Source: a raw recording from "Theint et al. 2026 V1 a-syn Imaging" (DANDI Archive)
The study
Lewy body dementias involve alpha-synuclein aggregates in cortical neurons and impaired visual perception. Thy1-jRGECO1a mice received V1 injections of alpha-synuclein pre-formed fibrils, which seed aggregates, or a control solution, and were imaged awake through a cranial window over the following months, to ask how this pathology affects spontaneous and visually evoked activity.

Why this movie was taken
It is one recording of many, not chosen for its content. Mouse 123, awake and head-fixed, 8 months after injection (fibrils or control not stated), upper layers of V1, 80 µm deep. The red calcium indicator jRGECO1a brightens in neurons and their processes when they fire; aggregates are not reported. By protocol, gratings in one of 8 directions were shown to the opposite eye for 1 s, with 3 s gray between; onsets and directions are not in the file. Left: fluorescence. Right: dF/F against each pixel's 30th percentile, black 0% to white +60%; faint flickering grain is photon noise. Imaged at 10 Hz, 4 raw frames averaged: 0.4 s per frame, 150 frames, 0 to 59.6 s. Pixels 1.1 µm. Rigidly aligned and smoothed; motion in depth and bleaching uncorrected. The picture may be rotated or mirrored.

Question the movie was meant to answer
Where and when does calcium fluorescence change in this field during grating presentation, if at all?

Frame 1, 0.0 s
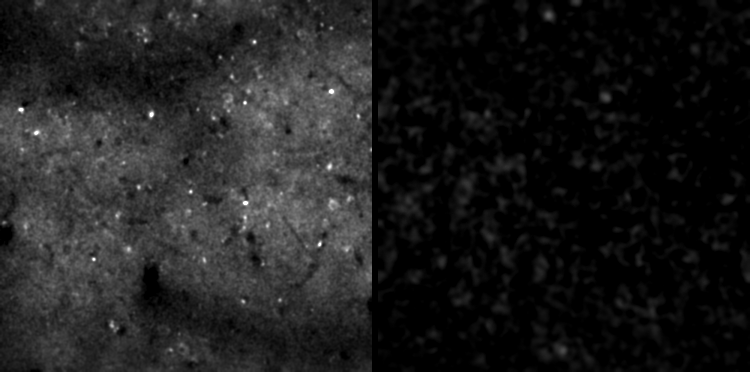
The field lies 80 µm below the surface of mouse visual cortex, probably in layer 1 or its border with layer 2. Pyramidal neurons there spread apical dendrites that meet local and long-range axons. In Thy1-jRGECO1a mice, mainly excitatory neurons carry the sensor. Spikes and dendritic depolarization open voltage-gated calcium channels, and calcium binding brightens jRGECO1a within a fraction of a second, then fades more slowly. The mostly diffuse glow fits neuropil, where many unresolved processes blend together, with few clear cell bodies. Blood vessels at or above this plane probably cast the broad dark bands, while the small dark gaps are likely vessel cross-sections or unlabelled cells. Compact bright puncta may be sensor trapped in lysosomes, known for jRGECO1a, or autofluorescent lipofuscin; they cannot be read as alpha-synuclein aggregates.

Gratings should drive orientation-selective neurons through retina and thalamus, while running and arousal can raise activity across the whole network. The recording asks which of these processes respond, and when.

At this moment the tissue is near its resting level: dF/F is low and patchy, close to photon noise, with only a few faint compact spots that might be weakly active cells or processes. No coordinated response is visible, and the animal's treatment cannot be inferred.

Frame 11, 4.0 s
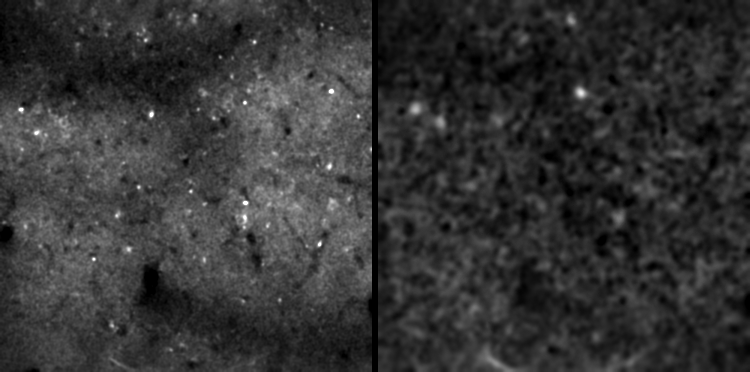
The network alternates between brief rises shared across the neuropil and sparse activity at single sites. The first shared rise comes at 0.4 s, about 6% above reference over nearly the whole field, and has halved by 0.8 s; a small branched patch in the upper right is weakly active with it. Around 0.8 to 1.6 s, compact sites brighten separately. The strongest, beside the small dark gaps right of centre, peaks at 1.2 s and is weaker by 2.0 s, which fits a brief spike burst followed by calcium clearance and sensor decay. Other sites take over by 2.8 s while the surrounding neuropil stays near rest, so these neurons are not firing together.

Two more shared rises follow, about 8% at 3.2 s and 10% at 4.0 s, with a return almost to rest between them at 3.6 s. Many axons and dendrites probably share an input, either grating-driven or arousal-related; without onsets these cannot be separated. The bright puncta keep their contrast, so a depth shift is not needed to explain it. At 4.0 s a thin, curved process lights up at the lower edge, probably a dendrite carrying calcium along its length.

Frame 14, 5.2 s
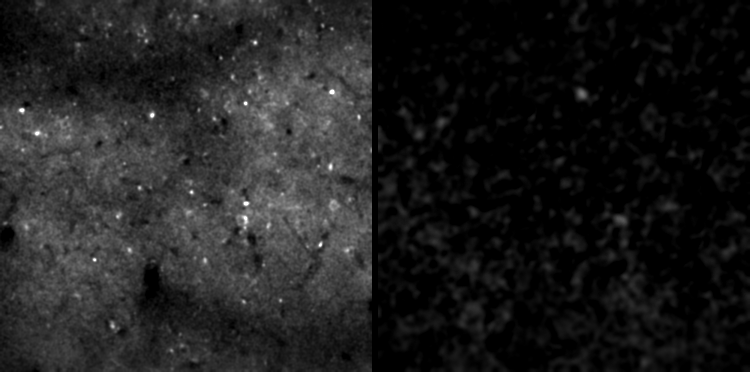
The shared neuropil rise wanes from about 10% at 4.0 s through 7% and 5% to reference level at 5.2 s, while individual processes keep their own timing. The compact site beside the dark gaps strengthens from 4.0 to 4.8 s, and the upper-central one stays bright throughout. Two neighbouring sites at the left swap dominance by 4.4 s, so they are probably separately driven cells or processes. A branched patch in the upper right brightens briefly at 4.4 s, and an elongated, slightly curved process near the gaps does so at 4.8 s, consistent with dendritic calcium transients.

At 5.2 s the compact sites weaken and the curved lower process is lost. In V1 neurons of other Thy1-jRGECO1a mice the signal half-decays in 0.11 to 0.18 s [PMC6181368], so calcium clearance after shared firing easily accounts for this pace. The bright puncta hold their contrast, which gives no sign of tissue movement. The branched patch was also weakly active at 0.4 to 0.8 s, one stimulus cycle earlier, but two events cannot establish a grating response.

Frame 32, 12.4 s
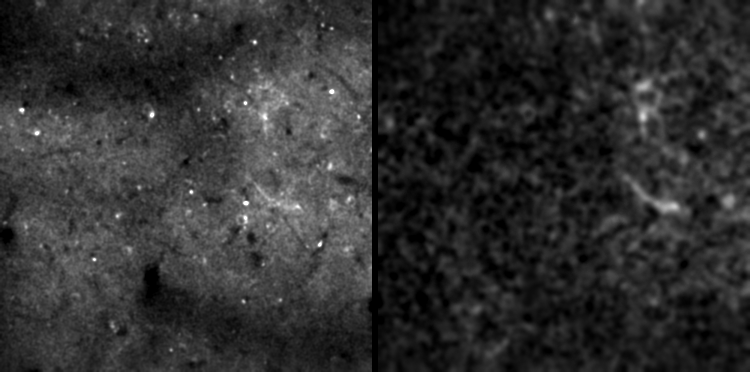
The neurons now show their clearest events: brief calcium transients in branched structures, mostly one after another rather than together. At 7.2 s a compact site at the lower left, with thin processes radiating from it, begins to brighten; it peaks at 7.6 s, among the strongest signals so far, and is gone by 8.4 s. This is probably a small cell body or dendritic branch point, with calcium entering during a spike burst or dendritic spike and then clearing. A compact site at the left was equally strong at 5.6 s and fired again at 7.2 s, and a ring-shaped cell in the upper right was active at 6.4 to 6.8 s.

The upper-right site, trailing a short process, brightens at 8.0 to 8.8 s and again at 12.4 s, now with a branching network and a separate curved process lit below it, as the neuropil rises by about 8%. The curved process is the one that lit faintly at 4.8 s. The site beside the dark gaps stays active on and off from 5.6 to 9.6 s, strongest at the start.

The upper-right arbor has now been active near 0.8, 4.4, 8.8 and 12.4 s, four events close to 4 s apart. That matches the stimulus cycle and makes it a candidate for a grating response, although the onsets are unknown.

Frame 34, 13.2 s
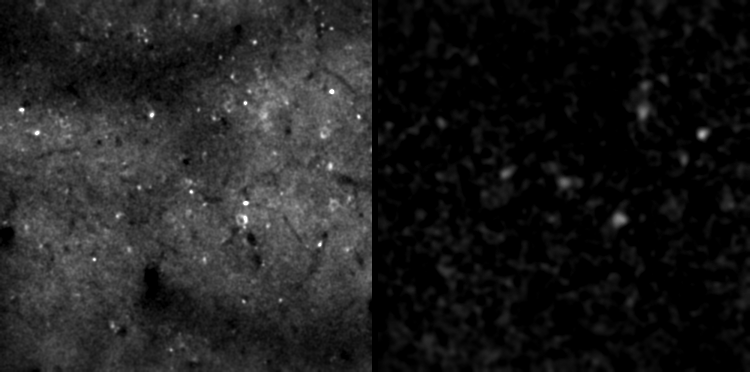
The dendritic event begins to fade at 12.8 s, when the curved process dims but its brighter end persists, a pace that calcium clearance could explain. The upper-right branch stays bright, and the signal is now strongest at its main site and at a spot further along the same thin process, so calcium probably lingers unevenly across one arbor. Separately, the site beside the dark gaps brightens abruptly.

By 13.2 s the neuropil drops from about 9% above its reference level to just below it, and the curved process disappears. The ring-shaped cell in the upper right, the site beside the gaps, also ring-shaped, and the arbor's main site stay lit. Rings fit cell bodies with sensor in the cytoplasm but little in the nucleus. With a sensor half-decay below 0.2 s in such mice, one step is long enough for thin processes to clear once firing stops; cell bodies, with less membrane for their volume, probably clear more slowly or are still firing. The dark vessel-like profiles show no consistent sharpening, so a shift in depth is not needed to explain the difference.

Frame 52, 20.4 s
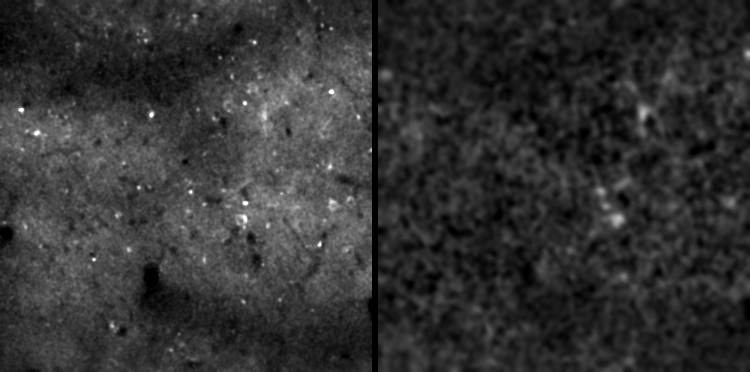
Neurons fire separately again after the neuropil reaches a low about 4% below reference at 13.6 s. At 19.2 s a compact site just left of centre gives the strongest event so far, with a thin process that forks below it; it is still bright at 19.6 s without the fork, and gone by 20.4 s. This is probably a small cell body or dendritic branch point with calcium spreading into its branches, and the thin branches clear first. Movement alone is a poor explanation, since the stable puncta nearby hardly change.

The ring-shaped cell in the upper right, bright at 13.2 s, brightens again at 14.8 to 15.6 s and most strongly at 19.2 s, and is dim in between. It does so with the surrounding neuropil both low and raised, so repeated firing of this cell is likely. The cell beside the gaps is also active at 14.8 and 18.8 to 19.6 s.

The neuropil rises modestly at 14.8 to 15.6 s, with a process lit at the lower edge at 16.8 s where one lit at 4.0 s, and then rises sharply to 9% at 20.4 s. The upper-right arbor's main site lights with that last rise, 8 s after its 12.4 s event, having shown only a weak signal near 16.0 s. A response to some gratings but not others is possible.

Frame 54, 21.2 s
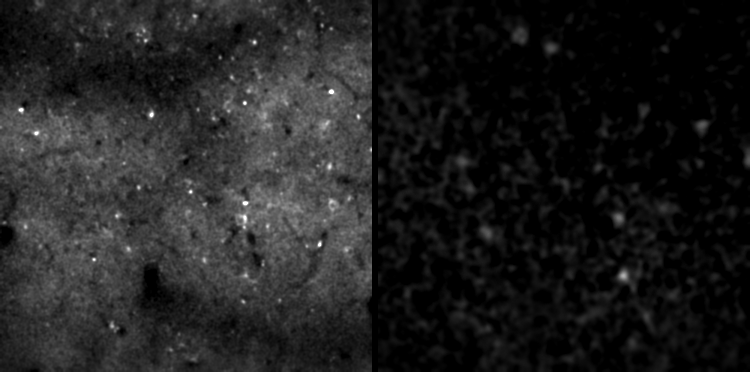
The neuropil loses its shared rise in two steps, from about 9% at 20.4 s to 3% at 20.8 s and to reference level by 21.2 s, while a few compact sites stay active. Calcium clearance after shared firing explains this pace, since the sensor half-decays within one frame interval in such mice. The fall is uneven, deepest in the upper right, which could reflect local differences in input. The dark vessel-like profiles do not sharpen consistently, so there is little sign of a depth shift.

The upper-right arbor's main site outlasts the first drop and then fades by 21.2 s, while the site beside the gaps declines but stays visible. The small puncta and short process near the gaps vanish sooner. A site below the gaps, faint at 19.2 s, is clear from 20.8 s; another appears at the upper centre, then one at the right by 21.2 s, probably separately firing cells or processes.

The shared rise at 20.4 s follows those at 4.0 and 12.4 s by about 8 and 16 s, multiples of the stimulus cycle, and the arbor was active each time. Grating-linked activity is therefore plausible, but onsets are unknown.

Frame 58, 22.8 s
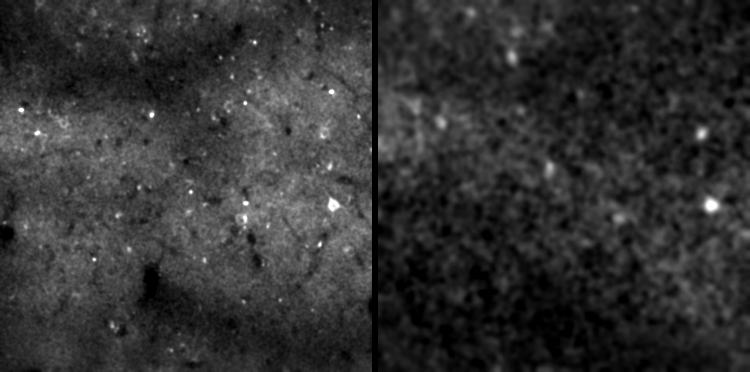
Individual neurons become active again as the network comes off a low point, and one gives the clearest cell-body event so far. The neuropil reaches its minimum at 21.6 s, about 4% below reference, with almost every site silent. At 22.0 s two compact sites in the upper field brighten first. By 22.4 s several more join, including a compact cell-like site at the left, while the neuropil rises.

The ring-shaped cell at the right, already visible at rest, brightens at 22.4 s and by 22.8 s shines with an angular outline, probably a pyramidal neuron firing a burst that loads its cytoplasm with calcium. Neighbouring puncta barely change, so movement is an unlikely cause. By then the left site and one of the upper-right cells have dimmed, so their events are staggered.

The neuropil recovers unevenly, to about 9% overall and most in the upper left, which could reflect local input. This rise starts about 1.6 s after the one at 20.4 s, out of step with the earlier 4 s spacing, so it may be spontaneous or arousal-related rather than grating-linked.

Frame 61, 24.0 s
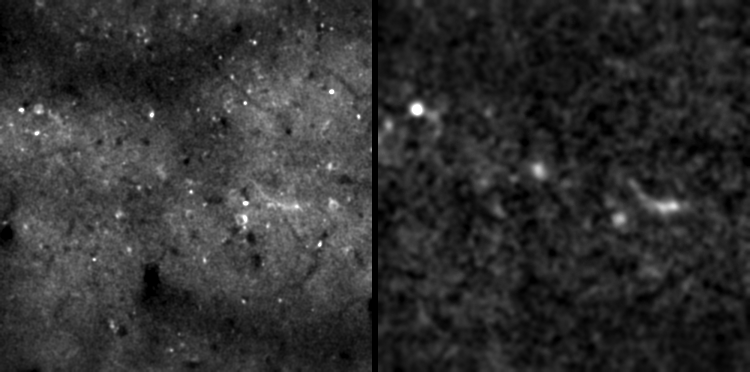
The network climbs over four frames to its strongest shared peak so far, about 17% above reference at 23.6 s, when the neuropil and many compact sites are bright together; it is half that by 24.0 s. Firing had already passed between cells: the right-hand cell dims from 22.8 to 23.6 s, a pace that fits calcium clearance, while a compact cell between it and the dark gaps flares at 23.2 s. The forked site left of centre that fired at 19.2 s is bright again at 23.6 s.

At 23.6 s the compact cell is joined by two processes, one rising obliquely and one running toward the right-hand cell. By 24.0 s the cell is lost and a continuous curved process remains. This is the same process that lit at 4.8 and 12.4 s without the cell, so it can be active independently and may belong to another neuron that crosses this cell; it could also be the cell's own dendrite, excited locally on those occasions.

A ring-shaped cell at the far left strengthens as the neuropil falls, so its signal does not simply follow the shared rise. The gradual build-up over more than a second differs from the abrupt earlier rises, and would fit arousal or spontaneous network activity as well as visual drive.

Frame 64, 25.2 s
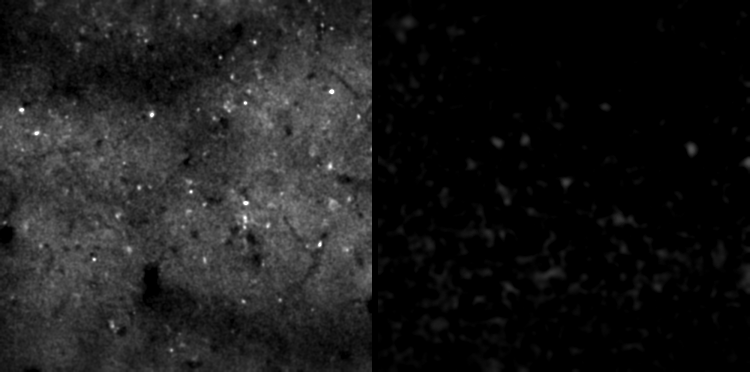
The shared activity now ends: the fall at 24.0 s was only partial, because the neuropil rises slightly again to about 10% at 24.4 s, mainly on the right, before dropping to reference at 24.8 s and below it at 25.2 s. The brief rise at 24.4 s comes 4 s after the one at 20.4 s, one stimulus cycle, but the upper-right arbor that accompanied several earlier rises stays silent, so a grating link remains a guess.

The curved process and the far-left ring-shaped cell dim by 24.4 s while the neuropil rises, which fits calcium clearing locally after firing. The process's thin arm fades first and its brighter end lingers faintly at 24.8 s, perhaps because more calcium entered there or it clears more slowly. Separate compact sites brighten briefly on the right at 24.4 s.

By 25.2 s the ring-shaped cells at the far left and beside the gaps have faded too, leaving stable puncta. The pace fits calcium clearance after shared firing stops. The outlines of small vessels change slightly through these last frames, so a little tissue or vessel movement may add to it.

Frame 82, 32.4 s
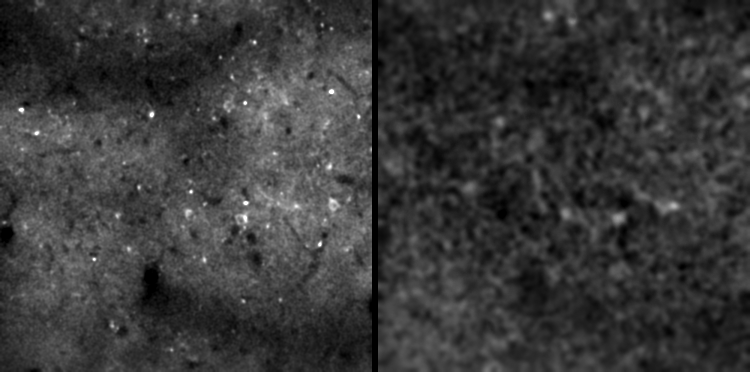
After the low at 25.2 s, individual neurons fire one at a time before the neuropil rises again. The ring-shaped cell at the right builds up from 25.6 s and peaks at 26.4 s, along with a compact site above it, then loses most of its signal by 26.8 s. This is its second strong event after 22.8 s, so a repeated spike burst is likely. At 27.6 s the neuropil is again about 4% below reference, yet the ring-shaped cell in the upper right is active. At 28.8 s the upper-right arbor lights at the same main site and with the same trailing process as at 12.4 and 20.4 s, again a multiple of about 4 s later. The cell beside the gaps then gives one of its strongest events at 29.2 s, brief and almost alone.

The neuropil falls to another low at 30.4 s, rises to 7% at 31.2 s with a strong, isolated cell-like event near the upper edge, drops back at 31.6 s, and reaches 12% at 32.4 s, slightly more at the lower left. The ring-shaped cell beside the gaps and the curved process seen at 24.0 s now appear together, which suggests recurrent local activity. The rise at 32.4 s lies 8 s after the one at 24.4 s, again compatible with the stimulus cycle.

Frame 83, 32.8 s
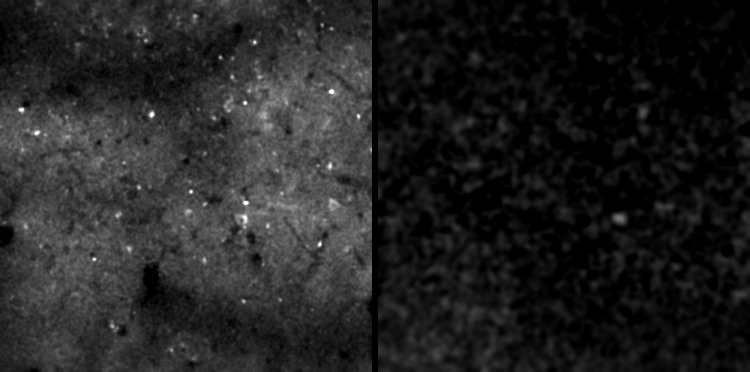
The network loses its shared rise within one 0.4 s step: the neuropil falls from about 12% to under 2% above reference, most in the upper right and least at the lower left. A sensor that half-decays in less than 0.2 s in such mice would lose most of its signal in this time if shared firing stopped abruptly, so calcium clearance is enough to explain it. The vessel-like dark lines do not sharpen consistently, which gives little support to a depth shift; the unevenness may reflect local differences in input.

The cell beside the gaps keeps a clear signal, while the curved process shrinks to a faint remnant of its brighter end and the compact site to the left of the cell goes dark. The thin process therefore clears sooner than the cell body, as its larger membrane area for its volume would predict. A small upper-right site also persists weakly at the arbor's position.

The shared rises at 12.4, 20.4, 24.4 and 32.4 s are all separated by multiples of 4 s. That fits grating-linked activity, although other rises fall outside this spacing.

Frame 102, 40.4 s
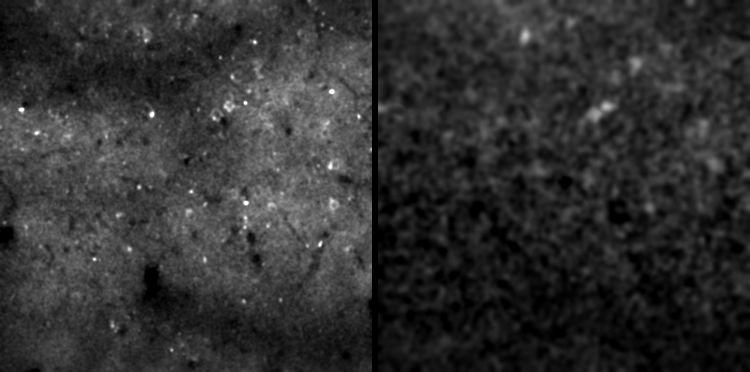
Local calcium events now separate clearly from the shared neuropil signal. The neuropil dips at 33.2 s, is raised by 6 to 9% from 33.6 to 34.4 s, falls gradually to a low at 36.0 s, recovers at 36.8 s mainly in the upper right, and dips again at 38.4 s. At 34.8 s the compact cell that flared at 23.2 s lights again together with the process running from it toward the right-hand cell; by 35.2 s only the process is faintly visible. The pairing has now been seen twice, which favours a real connection, though the process has also lit alone.

As the field stays low, two sites flare at 38.8 s, a ring-shaped cell at the left and a crescent in the upper right, and at 39.2 s four shine: these two, a site at the right with a tail below it, and a tapering one at the lower left. The right-hand site was already faintly active at 38.0 s. Strong signals over silent surroundings favour firing in those cells or dendrites.

By 40.4 s the neuropil is raised again by 8%, mostly in the upper field, and all but the crescent have faded. There, two adjoining ring-shaped cells are now bright, one overlapping the crescent's lower end, so firing probably continues in one and starts in the other. The rises at 32.4, 36.8 and 40.4 s are about 4 s apart, close to the stimulus cycle.

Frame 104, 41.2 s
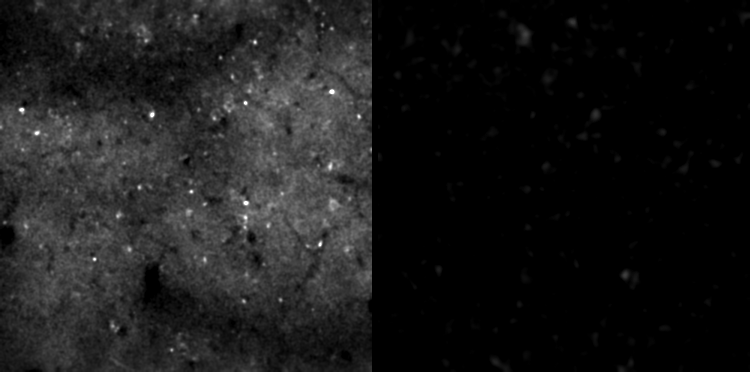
The two adjoining ring-shaped cells change independently before nearly all activity in the field drops. By 40.8 s the lower-left cell of the pair strengthens while its neighbour, active since 38.8 s, dims and the surrounding neuropil falls. Opposite changes in touching cells suggest a late spike burst in one as calcium clears from the other. A compact site above them holds its signal, and a ring-shaped cell at the lower edge brightens briefly.

By 41.2 s the neuropil is about 5% below reference almost everywhere, and only faint sites are left, including one below the dark gaps that was also active near 21 s. The lower-left cell drops from near its peak to about a fifth of it within 0.4 s. That is what a sensor half-decay of 0.11 to 0.18 s in such mice predicts once firing stops, so its loss does not require a depth shift; both ring outlines remain faintly visible.

The brief rise at 40.4 s comes 8 s after the one at 32.4 s, and the low at 41.2 s follows the one at 33.2 s by the same interval. This keeps a stimulus-linked rhythm plausible, though onsets are unknown.

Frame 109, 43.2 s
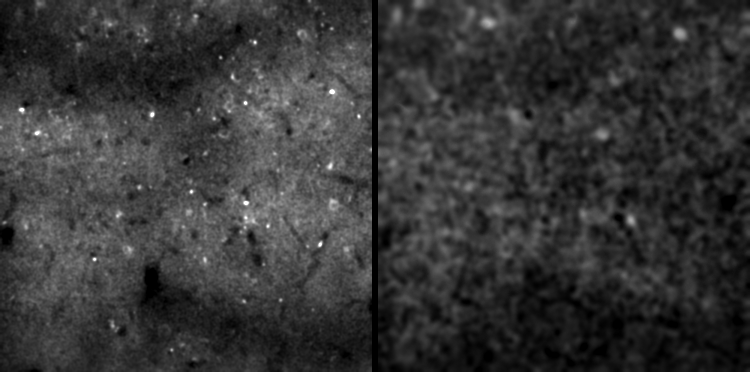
The neuropil recovers in two steps, while a few cells or processes run on their own schedule. At 41.6 s the network is still near its minimum, yet several compact sites brighten, including a tapering one at the lower left with a thin process rising from it. It lies at the position of the one seen at 39.2 s and stays faintly visible through 42.8 s as the surrounding neuropil rises and partly falls, so recurrent firing in one cell or dendrite is plausible. The site below the gaps also strengthens at 41.6 s and is lost by 42.0 s.

The neuropil returns to about 3 to 5% by 42.0 to 42.4 s, sags at 42.8 s, then climbs to 11% at 43.2 s, most at the left and centre and least along the lower field. A ring-shaped cell at the upper right and a compact site at the upper left now stand out, probably firing cells. Shared input could drive this rise. Beside the gaps the ring-shaped cell sits below its usual level while a small profile next to it lights up, which could be a neighbouring process firing or a slight local movement. The rise comes only 2.8 s after the one at 40.4 s, so it does not fit a simple 4 s rhythm.

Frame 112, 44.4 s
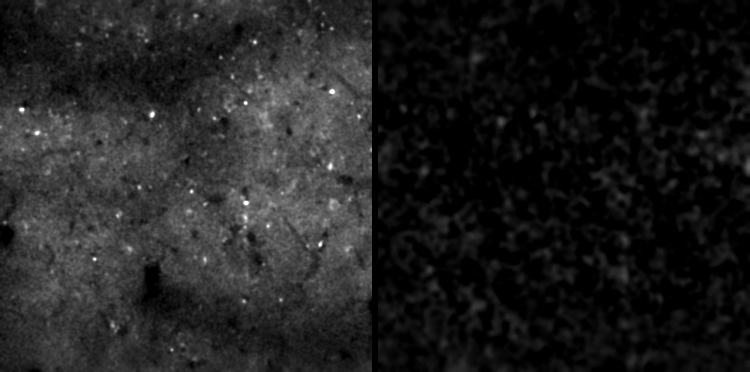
The network's shared signal now swings fast. The neuropil falls to 4% at 43.6 s, most along the lower and right side, rises to 13% over nearly the whole field at 44.0 s, then drops to reference level almost everywhere by 44.4 s, the largest single-step fall so far. Because jRGECO1a in such mice half-decays in 0.11 to 0.18 s, two separate volleys of shared firing 0.8 s apart could produce both falls, and neuropil in mouse V1 is known to carry coherent activity over hundreds of micrometres [PMC5519560]. The stable puncta hold their contrast. Small vessel outlines change slightly at 44.4 s, so a little movement may add to the last step, but it is not needed to explain the swings.

Some local activity stands apart. A compact site left of centre strengthens weakly at 43.6 s as its surroundings dim. At 44.0 s thin processes brighten at the upper right, perhaps axons or tuft dendrites, and a site at the right edge outlasts the final drop. The peaks at 36.8, 40.4 and 44.0 s are close to one stimulus cycle apart, although the rise at 43.2 s falls between.

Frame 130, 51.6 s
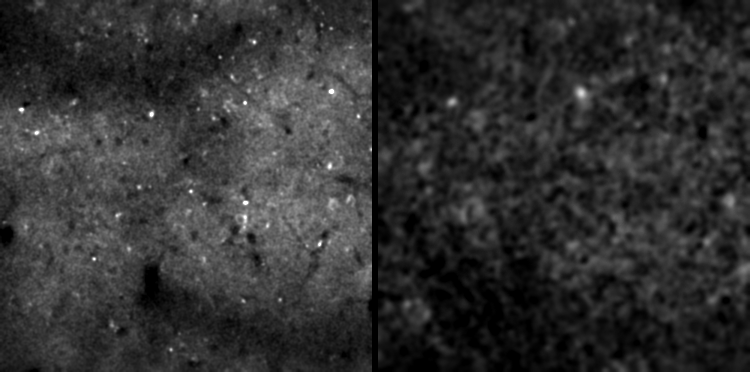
The neurons give a burst of local events, then scattered ones, and the shared signal falls to its lowest point so far before rebounding. At 44.8 s the neuropil is raised by 6% and the upper-right arbor gives its strongest event so far, 16 s after its last clear one, together with a chain of compact sites beside and below the dark gaps and a site at the right edge. It has largely cleared by 45.2 s. At 45.6 s other compact sites flare in the upper right while the lower field stays below reference. These have faded by 46.8 s, when the ring-shaped cell in the upper right shines almost alone. Another compact site lights at the lower left at 48.0 s, and little remains by 49.2 s.

The neuropil rises to 8% at 50.0 s, mainly at the left and centre, declines, and is 6% below reference at 51.2 s, when almost nothing is active except a small branched site at the left. One step later it is 9% above reference over all but part of the lower field. A compact site at the upper centre, faint at 48.0 to 48.4 s and absent between, is now the brightest, so a second spike burst in the same small cell or dendrite is plausible. The arbor's return a whole number of stimulus cycles later strengthens the case for a grating response there.

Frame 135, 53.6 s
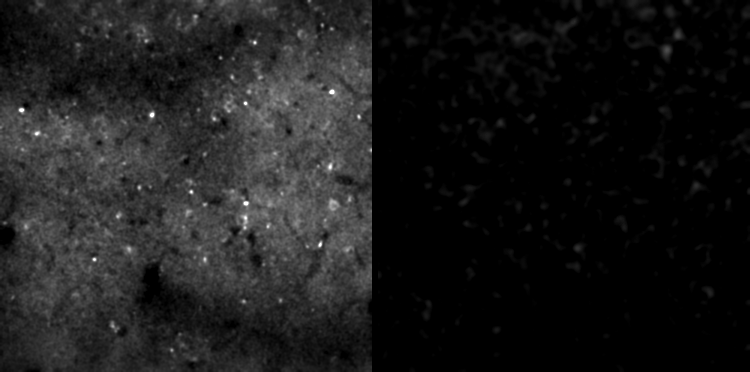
The neurons pass activity among a few local sites before the shared signal collapses. At 52.0 s the upper-centre site peaks, the right-edge site flares, and a triangular patch lights beside the dark gaps as the surrounding neuropil falls, so all three probably reflect firing in cells or dendrites. The upper-centre site is lost by 52.4 s, while the right-edge site dims then and is gone by 52.8 s, paces that fit calcium clearance. The patch shrinks to a compact spot and vanishes, and the ring-shaped cell beside it lights at 53.2 s; with stable puncta there, slight movement could mimic part of this.

At 52.8 s the neuropil partly recovers to 7%, while a compact cell-like site at the lower left and the lower-left cell of the adjoining upper-right pair brighten briefly.

By 53.6 s the neuropil is 3 to 4% below reference almost everywhere, least so in the upper field. Ring-shaped cells show more clearly against it because the diffuse glow has dimmed. Vessel-like profiles keep or lose contrast rather than gain it, so falling calcium, with no clear sign of a depth shift, is the simpler reading.

